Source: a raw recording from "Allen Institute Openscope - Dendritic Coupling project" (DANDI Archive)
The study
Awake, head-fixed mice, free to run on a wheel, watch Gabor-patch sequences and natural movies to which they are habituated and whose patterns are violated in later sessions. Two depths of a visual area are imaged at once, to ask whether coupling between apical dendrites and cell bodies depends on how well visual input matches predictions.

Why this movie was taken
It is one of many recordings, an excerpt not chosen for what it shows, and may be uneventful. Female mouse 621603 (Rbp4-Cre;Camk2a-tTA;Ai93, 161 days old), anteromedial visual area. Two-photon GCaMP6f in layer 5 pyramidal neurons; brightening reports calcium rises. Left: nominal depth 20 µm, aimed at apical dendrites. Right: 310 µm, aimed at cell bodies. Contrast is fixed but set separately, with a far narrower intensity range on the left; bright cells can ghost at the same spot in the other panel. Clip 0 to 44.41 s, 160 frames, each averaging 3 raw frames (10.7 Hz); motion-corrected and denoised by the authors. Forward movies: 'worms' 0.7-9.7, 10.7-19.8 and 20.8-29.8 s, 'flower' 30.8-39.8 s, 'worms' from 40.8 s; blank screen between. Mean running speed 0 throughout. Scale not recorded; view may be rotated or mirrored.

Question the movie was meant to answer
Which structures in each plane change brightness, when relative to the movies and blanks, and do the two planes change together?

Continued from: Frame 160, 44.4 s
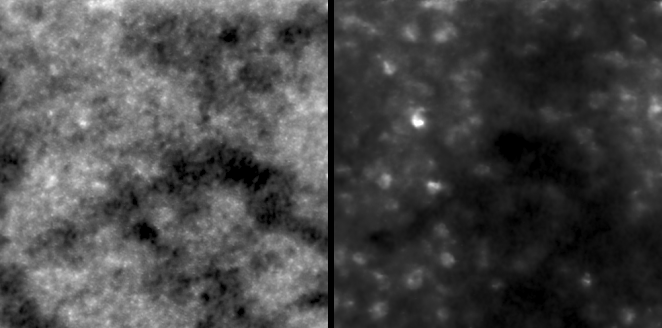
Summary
Layer 5 pyramidal neurons combine input near their somata with feedback reaching their apical tufts, and GCaMP6f reports spiking or local dendritic activity as calcium. In this still mouse, somata fired sparse, staggered transients, usually cleared within about a second, fitting brief spike bursts; they never all fired together. Small clusters came at 5.3-5.6, 8.9-9.5, 14.5-15.4 and 25.4 s, with lulls between, and one neighbouring pair fired strongly at 13.4-14.2 s. Clusters also appeared after the third 'worms' movie (29.9-30.4 s) and around the end of 'flower' (38.5-41.1 s, beginning before the movie ended), but only weakly in the first two blanks. 'Flower' itself drew few bursts, including two cells at 32.4 s. A last cluster came at 43.6-44.4 s. The tuft felt was not flat: it brightened slowly to a peak near 13-15 s, dimmed by 19 s, partly recovered, dimmed again near 32 s and rose to the end. Its discrete spots mostly tracked somata at matching positions, as ghosts would.

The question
The movie answers partly. In the deep plane, individual somata and a few process-like structures brighten, both during movies and in blanks. No reliable onset response is seen. Clusters recurred 4.4-4.9 s into the three complete 'worms' presentations, but the third used different cells and only one strong soma (5.6 and 15.4 s) was shared by the first two. Two other somata recurred near 2-3 s of the third and fourth. Such recurrences are no more frequent than random time shifts would give, so visual locking is unproven. Offset responses at 30.2 and 40.2 s are possible but inconsistent. The two planes do change together slowly: the tuft felt and the diffuse deep background rise and fall in parallel (correlation about 0.8), far too strongly for simple crosstalk and not locked to the movies. At the scale of single bursts, most apparent synchrony is probably ghosting. Superficial spots that seem to lead or outlast their somata do not show dendritic timing, since all are spread about 2.8 s to both sides, probably by denoising from neighbouring frames. In mouse V1, at least 40% of layer 5 somatic transients fade on the way to the tuft (PMC6974354); coupling here is neither shown nor excluded.

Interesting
1. The slow, plane-wide brightening shared by tuft felt and deep background could be a change in brain state that raises calcium in many overlapping processes while the mouse sits still. Even vessel shadows brighten somewhat, so out-of-focus light, blood volume or a common baseline shift may contribute. Confidence is high for the change and low for its cause. Pupil size, undenoised traces and a calcium-independent reference channel would test it.

2. A few superficial structures brightened with no deep cell directly beneath: a short streak at 14.2-14.8 s, and a thin beaded process and an arc at 39.9-41.1 s. They coincided with somatic clusters and could be real tuft dendrites. Confidence is low to moderate, since they are faint. Undenoised data, imaging each plane alone and tracing branches to somata would test it.

3. The mid-field soma on the shadowed zone's border and the diffuse cell across it rose together at 11.7 and 30.2 s, weakly near 22.9 s, but not at 14.5 or 40.5 s, when the soma fired without the diffuse cell. They may share some input. Confidence is low; full-session correlations would show whether the pairing exceeds chance.

